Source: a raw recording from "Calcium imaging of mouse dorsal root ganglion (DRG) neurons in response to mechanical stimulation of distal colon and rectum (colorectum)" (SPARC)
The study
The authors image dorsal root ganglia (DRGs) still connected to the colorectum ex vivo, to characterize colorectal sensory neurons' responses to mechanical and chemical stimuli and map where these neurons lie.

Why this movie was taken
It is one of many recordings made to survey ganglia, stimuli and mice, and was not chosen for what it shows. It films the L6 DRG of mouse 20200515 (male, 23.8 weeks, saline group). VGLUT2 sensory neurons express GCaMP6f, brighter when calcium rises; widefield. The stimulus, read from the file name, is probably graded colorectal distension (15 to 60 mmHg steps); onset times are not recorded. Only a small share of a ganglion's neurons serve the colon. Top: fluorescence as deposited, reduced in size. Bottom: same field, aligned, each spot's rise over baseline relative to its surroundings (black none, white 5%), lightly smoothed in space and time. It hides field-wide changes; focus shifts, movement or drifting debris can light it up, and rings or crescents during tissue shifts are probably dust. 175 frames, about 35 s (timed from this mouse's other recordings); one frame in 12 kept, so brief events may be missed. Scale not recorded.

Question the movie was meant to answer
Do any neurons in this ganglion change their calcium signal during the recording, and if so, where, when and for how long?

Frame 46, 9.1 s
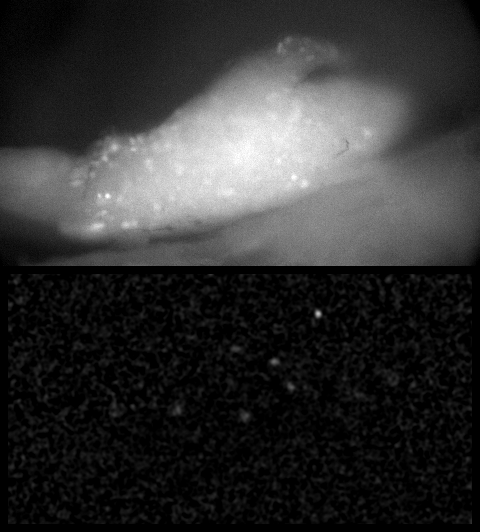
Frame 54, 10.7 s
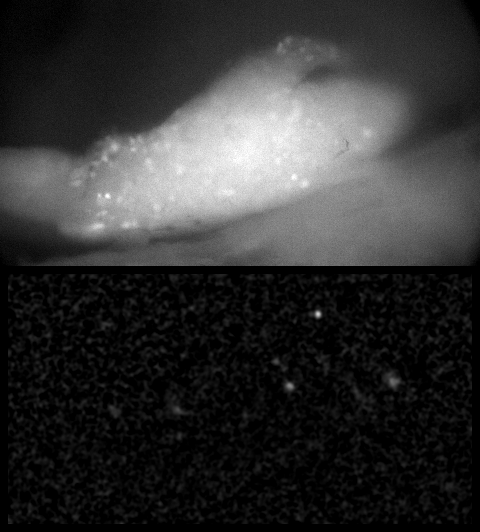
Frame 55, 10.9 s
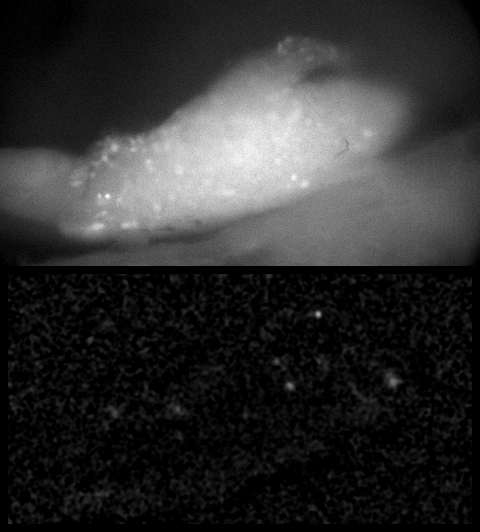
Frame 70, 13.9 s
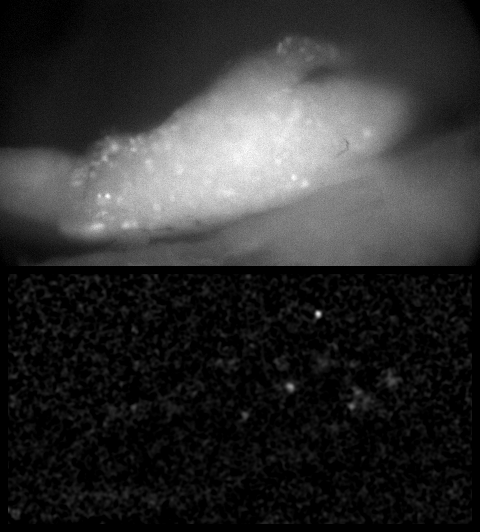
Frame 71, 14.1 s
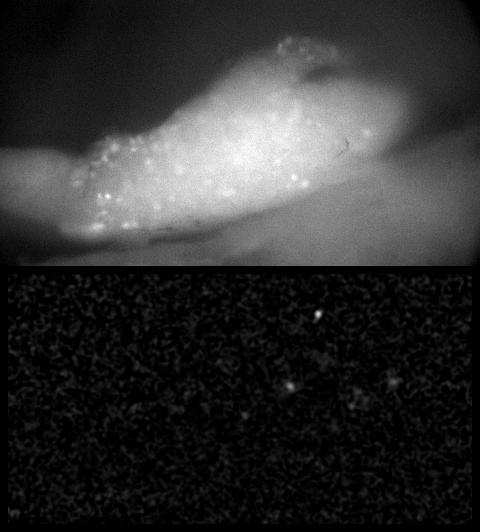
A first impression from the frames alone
The two cells that answer every round fade during the strongest round while others grow. Seen: the lobe cell is among the strongest signals at 9.1-10.9, 13.9-14.1 and 23.9 s. In the fourth round it peaks near 26.5 s, is weak by 28-29 s and is lost by about 30.4 s, while the ganglion is still displaced and other cells are at maximum. The deeper cell also weakens from 26.8 s to 29-30 s. Established: afferents can adapt, and strong drive can cause spike failure or depolarisation block. Inference: these may be low-threshold afferents that adapt or fail under strong stretch, giving a non-monotonic response. For the deeper cell, bright neighbours could lower a signal measured relative to surroundings; the isolated lobe cell is less exposed to that, but the larger displacement could have defocused it.

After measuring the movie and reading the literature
A gut-sensing neuron sometimes falls silent during stretch
One sensory nerve cell dims while a gut stretch still appears to be held and most of its active neighbours stay bright, but it does this in only three of eight apparent stretch rounds, so what it signals is not settled.

The tests that would settle this cannot be run: no pressure trace, stimulus times, spike recording or reference dye exists. What can be tested is whether one neuron's calcium really falls while the gut still seems stretched.

It does. In a side lobe of this L6 ganglion, one cell answers all four rounds of the main movie and fades in the fourth. Against its surround it goes from 8.3% to 3.0%; against silent lobe tissue, from 9.4 to 4.7%. It is still near 8% at 28.6 s and drops, intermittently, from about 29 s, later than the first reader described. Silent cells in the lobe keep their contrast and the spot neither shifts nor broadens, so defocus is unlikely. The fade is in the deposited fluorescence, not made by the processed panel.

The claim of two special cells does not hold. Of nine real spots active at the start of round 4, six hold or grow and three fall: the lobe cell, the deep cell and a third, noisy cell. Much of the deep cell's early fade comes from its bright surroundings: against the whole ganglion it stays at 5.0-5.5% until a late dip. It is silent when the lobe cell starts round 3 and active in gaps.

The meaning is weaker than it first looked. Over eight apparent rounds in two recordings, the lobe cell responds and then fades in three, including round 3 and one round of the repeat. It grows through two, rises slowly in another and barely answers two. Fading is therefore neither unique to the strongest-looking round nor constant. A striking 13.8% peak follows one repeat round as other cells fall, but clear release peaks occur in one of eight rounds. A neighbouring lobe cell also rises then, and the round 3 rebound begins before displacement falls. The cell shows no response in the one shear movie opened. Two movies at other depths cannot test it.

The best account is an afferent that adapts, or follows local contraction rather than steady stretch, with differences between rounds as a serious rival. Spike failure is untested and not needed. This is one cell in one mouse.

The source paper scores whether a cell responds at each step; in the passages read, it does not discuss response shape. The nearest known account is a review in which adaptation and activation by contraction are established for colorectal afferents. What is left as new is small: a single imaged cell with variable fading and one unexplained peak between rounds.

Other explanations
1. Plain adaptation to a maintained step: for R3, R4, D (3 of 8); against R1, R2, B and the R3 rebound. About 25% as sole cause.
2. Response to colonic contraction or local wall movement: for, the R3 rebound starts at frame 115 while displacement is still at its plateau (it falls from about 119), with the deep cell and c333 rising too; contraction is known to activate muscular afferents. Against: no contraction record. About 30%.
3. Response to release or unloading: for, one clear peak in 8 rounds (L1_3 B, 13.8%). Against: none after R1, R2, R4, A or D; C is weak (3.2%); R3 precedes release. A second lobe cell (308,54) also rises after B (6.5%), though it stays at 3.5-4.8% in C and D. About 10%.
4. Spike failure or depolarisation block: silence is not limited to the strongest-looking round. Untested; about 8%.
5. Different pressures or contractions between rounds: fits A and C; about 20%.
6. Defocus or movement: silent contrast stable, spot unshifted. A depth shift of this soma alone is not excluded; about 5%.
7. Surround subtraction: not for the lobe cell; explains much of the deep cell's early panel fade.

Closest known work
Nearest: PMC6288476 (opened, passages; review). Pelvic muscular afferents adapt more slowly to maintained distension than splanchnic ones, mesenteric afferents often adapt rapidly, and muscular afferents are activated by contraction. Same: adaptation and contraction sensitivity are established. Left as new: only one L6 soma seen by calcium imaging with variable fading and one peak between rounds.
PMC7991386 (opened in part): same laboratory and preparation; scores responses per step, not shape.
PMC6513768 (opened in part): 791 neurons, threshold classes; no loss of response at high pressure in the passages read; cautions that GCaMP amplitude varies between neurons for the same activity.
PMC13254814 (opened, passages; bladder preprint): low-threshold units that plateau, and rare constitutively firing units inhibited by noxious stimuli; different organ, and our cell has a quiet baseline.
PMC3791392 (opened, passages): maintained stretch of mouse colon gives maintained discharge in rectal endings; opposite behaviour.

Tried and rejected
- Defocus: tested with silent somata and spot shape, rejected as main cause.
- Surround artefact: three backgrounds; rejected for the lobe cell, accepted for much of the deep cell's early fade.
- Dimming of the field at frames 55-70 and 129-152: shared, removed by subtraction.
- Wrong soma in L1_3: the peak centres on 317.7,47.7, but neighbour 308,54 also rises then.
- My first reading, 'quiet under held stretch, brightest on unloading': narrowed, because release peaks are clear in 1 of 8 rounds and the R3 rebound starts before release.
- Matched pair: lobe-deep correlation 0.70-0.84 in three windows but 0.42 overall; the deep cell is silent at R3 onset.
- Specificity: 3 of 9 R4-onset responders fade, not two.
- Processing: the fade is in the deposited top panel, so the ratio panel did not create it. The movie keeps one frame in 12 and is reduced in size; this could hide brief events and make the late signal look intermittent, but is unlikely to make a fade over several windows. Round limits were chosen after seeing the data. Some spots in a check are edge or drift artefacts; its printout was cut at the end, so counts use a check.
- First alignment script failed and was redone.

